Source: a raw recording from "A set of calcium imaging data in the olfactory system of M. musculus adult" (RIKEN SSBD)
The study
In vivo two-photon GCaMP imaging of the adult mouse olfactory system (sensory neurons, their axon terminals in glomeruli, and mitral/tufted cells), comparing activity during nasal airflow and during odors at several dilutions.

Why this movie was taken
It is one trial of a concentration series in one mouse, with butyric acid and 'Hex' at several dilutions and blank trials. Here the odor is butyric acid 1:900 (read from the file label). The mouse is tracheotomized, with artificial sniffing at one cycle per 0.6 s (inferred). GCaMP3 reports calcium in olfactory bulb mitral/tufted cells, probably dendrites in glomeruli (inferred). Both panels show the same 509 x 24 µm strip, 0.66 µm per pixel. Top: gray fluorescence. Bottom: dF/F against the mean of 48-53 s, blurred by 4 µm; black no change, red +30%, yellow +80%, white +150% or more, blue -25%, cyan -50%. Frames are 0.106 s apart, each the mean of 3 scans, covering 48.0-69.8 s of a 73 s recording. Stimulus times are not recorded; odor onset near 55 s is inferred, and its end is unknown. There is no motion or bleaching correction, and detector offset is not subtracted, so drift can mimic or mask changes.

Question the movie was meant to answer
Does calcium in mitral/tufted cells change during this odor dilution, and if so where along the strip, when and in which direction?

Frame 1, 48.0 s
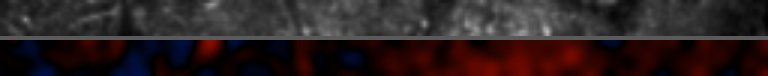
Mitral and tufted cells are the olfactory bulb's output neurons. Each typically sends one apical dendrite into a single glomerulus, where its tuft receives glutamate from sensory axons that share one odorant receptor. Periglomerular and short-axon cells shape that input, so an odor can excite one glomerulus while its neighbours are suppressed. Depolarization and spikes admit calcium, which GCaMP3 reports with a lag that smooths single 0.6 s sniffs but need not hide them. Airflow alone can also drive some sensory neurons, so baseline activity need not be silent. The trial asks which tufts butyric acid at 1:900 recruits or inhibits.

At this point, about 7 s before the inferred odor onset, the strip is probably in its airflow-driven resting state. The densely textured, brightest neuropil, probably one glomerulus's dendritic tufts, sits modestly above its own 48–53 s mean, as do neighbouring stretches more weakly, whereas the dimmer neuropil toward the opposite end shows only small, mixed deviations. The broad elevation may be a sniff-coupled or spontaneous calcium rise shared by tufts of that glomerulus, but one frame cannot separate this from slow drift or a focus shift. Dark gaps in the fluorescence are probably vessels or unlabelled tissue between glomeruli.

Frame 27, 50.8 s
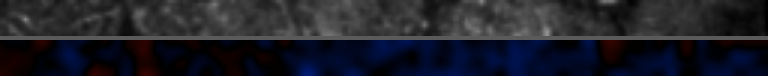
The tufts of the brightest glomerulus are cycling around a resting level once per sniff, with no lasting change. Their calcium signal crests about 8% above its mean at 48.1, 48.7, 49.3, 49.9 and 50.4 s and dips 5–9% below it between crests, and it is low again now. So quick and regular a return argues against slow drift as the cause of the opening elevation.

The crests are 0.6 s apart, the inferred sniff period. The tufts are therefore probably driven by airflow-sensitive sensory axons, which have been reported for about half of glomeruli (PMC13116878), and GCaMP3 is fast enough to follow each sniff. The blank trial of this mouse shows the same 0.6 s period in all territories, so the rhythm needs no odor, although breathing-like tissue movement at the pump rate could add to it. The neuropil toward the fibrous end carries the cycle only weakly, which favours a glomerulus-specific input over a global brightness change.

Tissue motion also contributes: from 50.2 to 50.5 s the whole strip shifts by about 1 µm, leaving paired gains and losses, so the 50.4 s crest and the brief dip beside the dark gap are poor evidence of calcium change.

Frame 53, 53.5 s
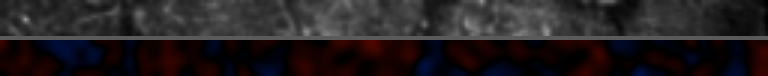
The mitral/tufted tufts are still cycling around rest with each sniff before the inferred odor onset. In the brightest glomerulus calcium crests near 51.0, 51.7, 52.2, 52.9 and 53.4 s, still 0.6 s apart, while the cycle rides on a slow sag: from 52.4 to 53.3 s even its crest stays below the mean, with the deepest trough, about 13% low, at 53.2 s. It is now back near its mean.

The unbroken 0.6 s spacing strengthens the case for airflow-linked input. The slow sag is separate from it and could be a wandering of background drive or a slight focus change.

The fibrous end follows its own slower course. It climbs to about 9% above its mean at 51.8 s and is raised again at 52.3 s, when the bright glomerulus is close to its mean, and returns to rest by 53.1 s. Such local differences suggest partly separate inputs, although small tissue or focus movements could contribute. The low in the bright glomerulus reversed within a second, so it is not sustained inhibition.

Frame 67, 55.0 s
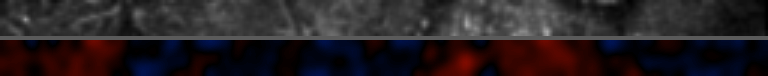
The mitral/tufted processes are still within their resting range at about the inferred odor onset. Calcium at the fibrous end rose by 6–10% at 54.7–54.8 s, up to the dark gap that borders it, and is about 5–7% raised now; it rose as far at 51.8 s without any odor. The brightest glomerulus keeps its 0.6 s cycle on a slightly low base, with troughs of 6–10% at 53.8, 54.3 and 54.9 s and small crests between them, and it has just swung to about 7% above its mean. Neuropil between them stays near or slightly below its mean, which argues against a global brightness change. Butyric acid may be starting to recruit these tufts, but a sniff-linked high would look the same; persistence will help separate them.

The dip at 53.7 s spanned almost the whole strip and fell at the expected trough of the cycle, so a shared airflow trough or brief movement explains it better than inhibition of one glomerulus.

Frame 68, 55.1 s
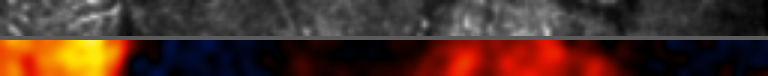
The mitral/tufted processes at the fibrous end are now strongly excited, the first change clearly beyond the resting fluctuations. Within about 0.1 s their calcium signal jumps from a weak rise to roughly 50–90% above baseline, highest in the fibres beside the dark gap. Such an abrupt, shared rise suggests that many processes received a synchronous volley, probably from butyric-acid-sensitive sensory axons as the first odor-laden sniff arrived. GCaMP3 follows spikes with a lag, so the input probably began slightly earlier.

The response stops sharply at the dark gap, and neuropil just beyond stays near or slightly below its mean. This fits a glomerular border and argues against a general brightness change; a focus shift is unlikely to give so large, one-sided a gain while the fibres remain recognisable.

The brightest glomerulus also rises, to about 30%, only modestly beyond its earlier highs, so weaker odor drive or airflow remains possible. The slight lows between them are no larger than before, so there is no evidence yet of lateral inhibition.

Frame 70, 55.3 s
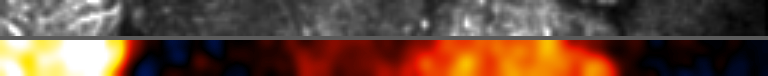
Butyric acid is now probably exciting two glomerular territories, with different strength and timing. At the fibrous end, mitral/tufted calcium keeps climbing, mostly within the first 0.1 s, and reaches about 150% or more above baseline beside the dark gap, where the scale ends. Continued firing and GCaMP3's slow binding could both sustain that climb.

The brightest glomerulus rises more gradually across nearly its whole width, to roughly 40–65%. This exceeds its resting highs, so airflow alone is now a less likely explanation. A low-affinity receptor does not explain its smaller response: in this mouse's 1:8100 trial the same glomerulus reaches about 115% by 55.3 s, and at 1:100 it scarcely responds. Stronger inhibition at higher concentration could do this, as proposed for other mitral/tufted glomeruli that respond less as concentration rises (PMC11908152); weakened sensory input is also possible.

The neuropil on the inner side of this glomerulus also brightens weakly, up to a fairly distinct edge of its own. That may be a third, weakly driven tuft or out-of-focus light from its neighbour. Tissue just beyond the dark gap and past the bright glomerulus stays near baseline, with small, shifting lows, so excitation remains local and lateral inhibition is not directly visible.

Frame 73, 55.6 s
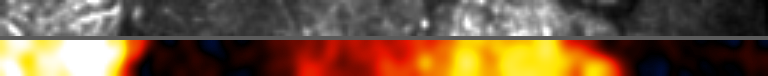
The two odor-responsive territories now diverge in time course. At the fibrous end, mitral/tufted calcium holds near its earlier peak, roughly 150% beside the dark gap where the scale ends, so continued input, slow calcium clearance or GCaMP3's slow decay is sustaining it. The brightest glomerulus climbs to about 80% by 55.5 s, then levels off. Its slower, smaller rise is unlikely to mean that the odor is too weak for its receptor, because the 1:8100 trial drives it faster and further; early inhibition that cuts the rise short is a better guess.

The neuropil on that glomerulus's inner side stays weakly raised, near 15%, until 55.5 s, then rises to about 25%, and to 35% in places, in the last 0.1 s, while its bright neighbour barely changes. That mismatch weakens my suggestion of spilled light and favours a separate, weakly driven tuft, perhaps catching the next sniff. However, its texture also shifts between frames, so a focus change could contribute, and persistence must decide.

Neuropil beyond the dark gap and past the bright glomerulus remains near baseline, with no sustained inhibition.

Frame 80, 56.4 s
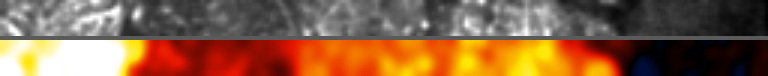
Butyric acid excitation is probably spreading to the previously quiet mitral/tufted neuropil beyond the dark gap. It stayed at rest through 55.7 s, stepped to about 8% with the sniff at 55.8 s, and has now jumped within about 0.1 s to roughly 20%, up to the border of the inner-side tuft. So late a start suggests a weakly driven glomerulus that needs more than one odor-laden sniff. This mouse's other trials agree: the same stretch starts near 55.5 s at 1:100 and does not respond at 1:8100. The bright glomerulus does not rise with it, arguing against general brightening.

The inner-side neuropil stayed raised, supporting a separate weak tuft. Its calcium and the fibrous end's peak near 55.8 s, sag by 56.1 s and recover from 56.3 s. Following the 55.1 s onset, this fits renewed input each 0.6 s sniff. The bright glomerulus follows the sniff too, but nearly half a cycle out of step: it dips to 66% at 55.8 s, peaks at 84% at 56.1 s and is back at 65% now. Before the odor it moved in step with the inner-side neuropil, so the odor has probably shifted the timing of its input or inhibition.

A small bright process just beyond the gap has also strengthened gradually, so the gap is not an exact response border as I had suggested. Tissue past the bright glomerulus still shows no sustained inhibition.

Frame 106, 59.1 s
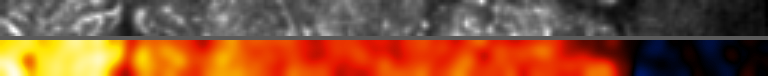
Butyric acid has now recruited the mitral/tufted neuropil beyond the dark gap, sniff by sniff, while the brightest glomerulus weakens. The newly active stretch peaks once per 0.6 s sniff, at about 60% near 57.1 s, 71% at 57.6 s and 77–78% at 58.3 and 58.9 s, and falls back to 20–45% between peaks. This growth over four to five sniffs suggests weak sensory drive that builds with each one, or a gradual release from local inhibition.

The brightest glomerulus keeps cycling about half a sniff out of step with its neighbours, and its crests shrink steadily, from about 75% at 56.7 s to 54% at 57.9 s and 39% now. This could reflect receptor adaptation, presynaptic depression or inhibition. Inhibition from the middle stretch is not needed, because in this mouse's 1:8100 trial the same glomerulus also fades, from nearly 140% to about 60%, while that stretch stays silent.

The fibrous end and inner-side tuft rise and fall with the middle stretch, the fibrous end swinging between roughly 100% and 140%, which fits one volley of sensory input per sniff. Tissue past the bright glomerulus shows only weak, patchy lows, no larger than those in the blank trial.

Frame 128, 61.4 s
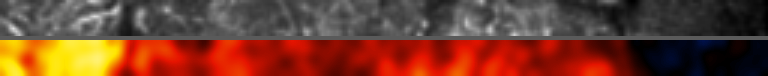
Butyric acid drives the mitral/tufted territories once per sniff until about 61 s, and then the response begins to collapse. The fibrous end and the neuropil beyond the gap peak together at 59.4, 60.0 and 60.7 s, at about 130% and 75%, and sag between to about 90–110% and 40–50%. The peaks are 0.6 s apart and hardly shrink, so their sensory input was not fading. The inner-side tuft peaks with them, slightly earlier, at 40–50%.

The brightest glomerulus does the opposite: its crests, shrinking from 39% to 26%, fall in its neighbours' troughs, and its lows of 13–19% fall at their peaks. Lateral inhibition could produce the opposition, but in the blank trial the same glomerulus is also about 0.3 s out of step without any odor, so a different sniff phase of its own input is sufficient.

The 61.2 s peak is the first to fall clearly short, at about 110% and 47%, and by 61.4 s the fibrous end, near 77%, and the stretch beyond the gap, near 26%, sit below their earlier troughs. So sudden a change suggests odor offset more than adaptation. Tissue past the bright glomerulus is 1–2% low, less than in the blank, which gives no support for inhibition there.

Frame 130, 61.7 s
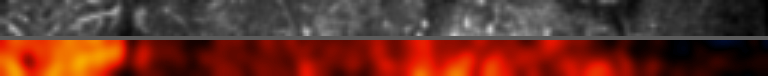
Excitation is draining quickly from the mitral/tufted processes at the fibrous end and beyond the dark gap, probably because the odor has ended. Within about 0.2 s the fibrous end falls from near 80% to roughly 50%, a decline that GCaMP3's decay after reduced firing could produce. The stretch beyond the gap drops from about 26% to 12%, well below its earlier odor-period troughs. A sniff trough is due about now, but this depth goes beyond it. In this mouse's 1:100, 1:8100 and 'Hex' trials the driven glomeruli break below their troughs at the same 61.4–61.5 s, which favours a common odor offset over adaptation.

The brightest glomerulus instead holds near 25%, and its inner-side tuft changes little, so the loss is not general dimming. Their different timing again fits separate inputs or less inhibition from falling neighbours, though neither is proven. Tissue past the bright glomerulus returns from faintly low to slightly above baseline, as release from lateral inhibition would predict, but that shift is no larger than resting flicker.

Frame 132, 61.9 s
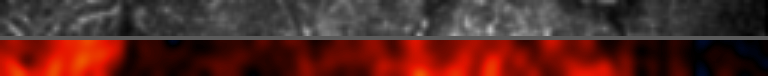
The mitral/tufted processes at the fibrous end keep losing calcium without a rebound, so their odor drive has probably stopped or fallen sharply. Their signal slips from roughly 50% to 30%, less than half its 61.4 s level after about 0.5 s. GCaMP3 itself can decay within about 0.2 s in heart cells (PMC4630588), so the indicator is fast enough for this pace and some dwindling firing or slow calcium clearance may stretch it. Counting from the 60.7 and 61.2 s peaks, another sniff-linked high was due about now. Its absence strengthens the case for odor offset, though a shifted rhythm remains possible.

The small process just beyond the gap drops steadily from about 15% to below 5% while remaining recognisable; its neighbouring neuropil is nearly at baseline. The brightest glomerulus stays near 20–25%, so recovery is glomerulus-specific, perhaps because its input lingers. Tissue past it is mixed and near baseline, giving no clear sign of inhibition or its release.

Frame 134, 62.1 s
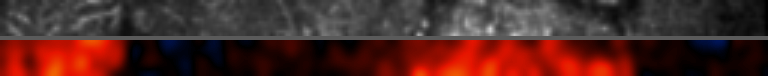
The inner-side tuft is now losing its calcium signal, while the brightest glomerulus stays active and shows a clear border between them. The tuft falls steadily from about 14% to 6% as its bright neighbour rises from about 20% to 26%. This supports separate inputs and argues against light spilling across, although the two also cycle at different sniff phases and a sub-micrometre tissue shift may contribute.

The fibrous end has stopped falling, holding near 27%. Pure indicator decay should have continued, so some firing probably persists there, driven by residual odor, airflow or activity that outlasts the odor. The bright glomerulus's small rise could reflect the sniff or reduced inhibition, but is within flicker.

Beyond the dark gap, mitral/tufted neuropil reaches baseline, with patches slightly below it in two successive frames. These could be early post-odor suppression, but are as small as resting lows.

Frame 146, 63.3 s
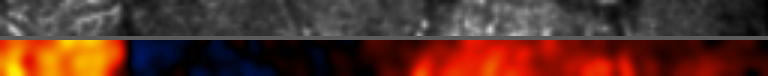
Activity that outlasts the odor drive has probably re-excited the mitral/tufted processes at the fibrous end. Their calcium climbs from about 27% to 50% by 62.7 s, eases to 40%, then reaches about 54%. The same late rise follows the collapse in this mouse's 1:100 and 1:8100 trials, but not the 'Hex' trial, where these processes were only weakly driven, or the blank. That fits an after-response of strongly excited cells or their sensory axons; odor lingering in the nose is also possible.

The brightest glomerulus also has crests of about 27% at 62.1, 62.7 and 63.3 s, with dips to 17–19% between them. That 0.6 s spacing matches the inferred sniff. Its last two crests coincide with those of the fibrous end, weakening the case for mutual inhibition, although the inner-side tuft's different phase means cyclic tissue movement may contribute.

Tissue past the bright glomerulus, silent throughout the odor, now brightens to 6–10% in pulses at the sniff period. The other odor trials show a similar rise after 62 s, larger than in the blank, so it may be a weak offset response, as reported for cells around glomeruli (PMC3578271), or release from suppression.

Beyond the dark gap, neuropil now stays about 2–3% below baseline. This could be post-excitatory suppression or lateral inhibition, but slow drift could mimic so small a loss.

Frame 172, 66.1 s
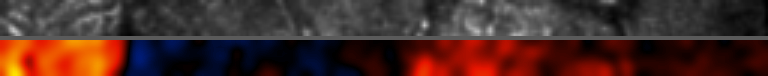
The mitral/tufted processes at the fibrous end and in the brightest glomerulus remain excited, cycling with each sniff. The fibrous end crests at about 60% at 64.0, 64.5 and 65.1 s and dips to 40–50% between; the bright glomerulus crests at about 30% almost together with it and dips to 14–20%. Both are near a trough now. These crests are 0.6 s apart, and their near-shared timing further weakens the case for mutual inhibition. The re-excitation has now lasted over 3 s, so GCaMP3 decay alone cannot explain it; lingering odor or continued firing is more likely.

Tissue past the bright glomerulus peaks at about 12% near 63.5 s and then fades to about 5%, so its post-odor rise is transient.

Beyond the dark gap, the neuropil stays roughly 4% below baseline, up to 10% beside the gap, and by 65.7 s the inner-side tuft has also sunk to baseline. In this mouse's 1:8100 trial the fibrous end is just as active at this time, but the middle stretch, never excited there, shows no such low; at 1:100, where it was excited, it does. This favours slow post-excitatory suppression over lateral inhibition from the fibrous territory. Uniform drift cannot explain opposite signs, and local drift would have to repeat between trials.

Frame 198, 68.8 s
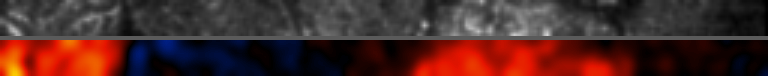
The fibrous end's mitral/tufted processes are slowly winding down, while the brightest glomerulus holds its modest excitation. Fibrous calcium still crests once per sniff, but the crests fall from about 54% at 66.3 s to 49–50% at 67.5–68.2 s and 42% at 68.7 s, with dips to 30–38%. That slow loss fits firing sustained by a shrinking drive, whether lingering input or activity within the bulb.

The bright glomerulus cycles steadily between about 13% and 26%, with no decline. Its crests, at 66.4, 67.1, 67.7, 68.3 and 68.9 s, are 0.6 s apart and lag the fibrous end's by about 0.1–0.15 s, so the two share the sniff rhythm without rising at exactly the same moment. Tissue past it has returned to within 2% of baseline.

Beyond the dark gap, the neuropil stays roughly 4% low as fibrous activity declines. This again favours slow post-excitatory suppression over inhibition tracking the fibrous territory, though the loss is close to the largest slow excursions of the blank trial.

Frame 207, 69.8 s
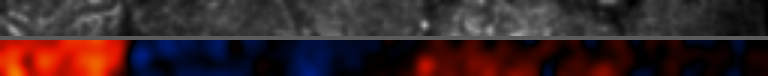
The brightest glomerulus and the fibrous end both stay mildly excited as the recording window closes, still pulsing with each sniff. The glomerulus drops from about 26% to 15% at 69.2 s, recovers to 22%, then falls to roughly 7% at 69.8 s. Its troughs lie 0.6 s apart. The last is the lowest since the odor, but its mean over the last two cycles is still about 20%, so one trough is not full recovery, and sniff-coupled tissue movement may contribute.

The fibrous processes cycle between about 23% and 37%, cresting near 69.3 s, which suggests persistent firing or lingering sensory input that is still declining. Beyond the dark gap, neuropil stays about 4% low, favouring post-excitatory suppression, with local drift still possible.

Overall, butyric acid excited these territories with different delays and strengths: the fibrous end abruptly and most strongly, the bright glomerulus early but with a fading response, and the middle stretch late, growing over several sniffs and then probably suppressed.

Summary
Mitral and tufted cells receive odor input through dendritic tufts in glomeruli, where receptor-specific sensory axons excite them and local interneurons shape the response. GCaMP3 reports the resulting calcium with a lag, but fast enough here to follow each 0.6 s sniff.

From 48 to 55 s, the tufts cycled around rest at the sniff period, most clearly in the brightest glomerulus (about 7% either way). Processes at the fibrous end then jumped to about 60% at 55.1 s and 150% soon after, as a synchronous sensory volley would produce. The brightest glomerulus rose to about 80% by 55.5 s and then faded, to a sniff-averaged 23% by 60 s. Its inner-side neuropil followed weakly. Neuropil beyond the dark gap joined at 56.4 s and grew sniff by sniff to peaks near 78% at 58.3–58.9 s.

All strongly driven territories except the bright glomerulus collapsed from 61.4 s, probably at odor offset. The fibrous end rebounded to 50–60% crests and was still near 30% at 69.8 s; the bright glomerulus stayed about 20% raised. The middle stretch settled about 4% below baseline, and tissue past the bright glomerulus rose transiently to about 10% near 63.5 s.

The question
Yes: mitral/tufted calcium changes, mainly upward, and excitation is clear in place, time and direction. The 55.1 s frame shows the fibrous end and, more weakly, the brightest glomerulus rising while the neuropil between stays at rest; 59.1 s shows activity from the fibrous end through the brightest glomerulus, but not past it. The late decrease in the middle stretch is small and less certain.

Odor as the cause is well supported. In the blank trial of this mouse no territory's sniff-averaged change exceeds about 13% (single sniff crests reach 23%), and the 1:100, 1:8100 and 'Hex' trials start near 55.0–55.1 s and collapse at 61.4 s. Stimulus times remain inferred, and there is no repeat of this dilution here. The blank has a somewhat different focus or position, and dF/F sizes should not be compared between dim and bright tissue because the detector offset is included.

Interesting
1. The two territories depend on dilution in opposite ways. The middle stretch starts near 55.5 s at 1:100, at 56.4 s here, and not at all at 1:8100, so its delay probably reflects weak sensory drive. The bright glomerulus is nearly silent at 1:100, reaches about 80% here and almost 140% at 1:8100. Inhibition that grows with concentration is one explanation, as modelled for other mitral/tufted glomeruli (PMC11908152); weakened sensory input is another. The pattern is clear across these single trials, its cause is not. Imaging sensory terminals across dilutions, and blocking local GABA receptors, would separate them.

2. The odor shifts sniff timing. The bright glomerulus moves in step with its inner neighbour before odor, runs about 0.28 s (half a cycle) out of step during it, and is nearly in step again by the end. In the blank trial, however, it is out of step throughout, so its resting phase varies between trials. A recorded sniff signal and motion correction would show whether this is a change of neural phase.

3. The fibrous end is re-excited after the collapse and stays active for over 7 s. The same happens at 1:100 and 1:8100, but not with 'Hex', so it follows strong excitation. Continued firing, lingering odor or offset rebound could explain it; photoionization recording of odor at the nose would help.

4. The middle stretch's low follows its own excitation: it is present at 1:100 and absent at 1:8100, where the fibrous end was equally active. This favours post-excitatory suppression over lateral inhibition from the fibrous end. Confidence is moderate because the loss is close to slow excursions of the blank; repeats with a calcium-insensitive reference would test it.

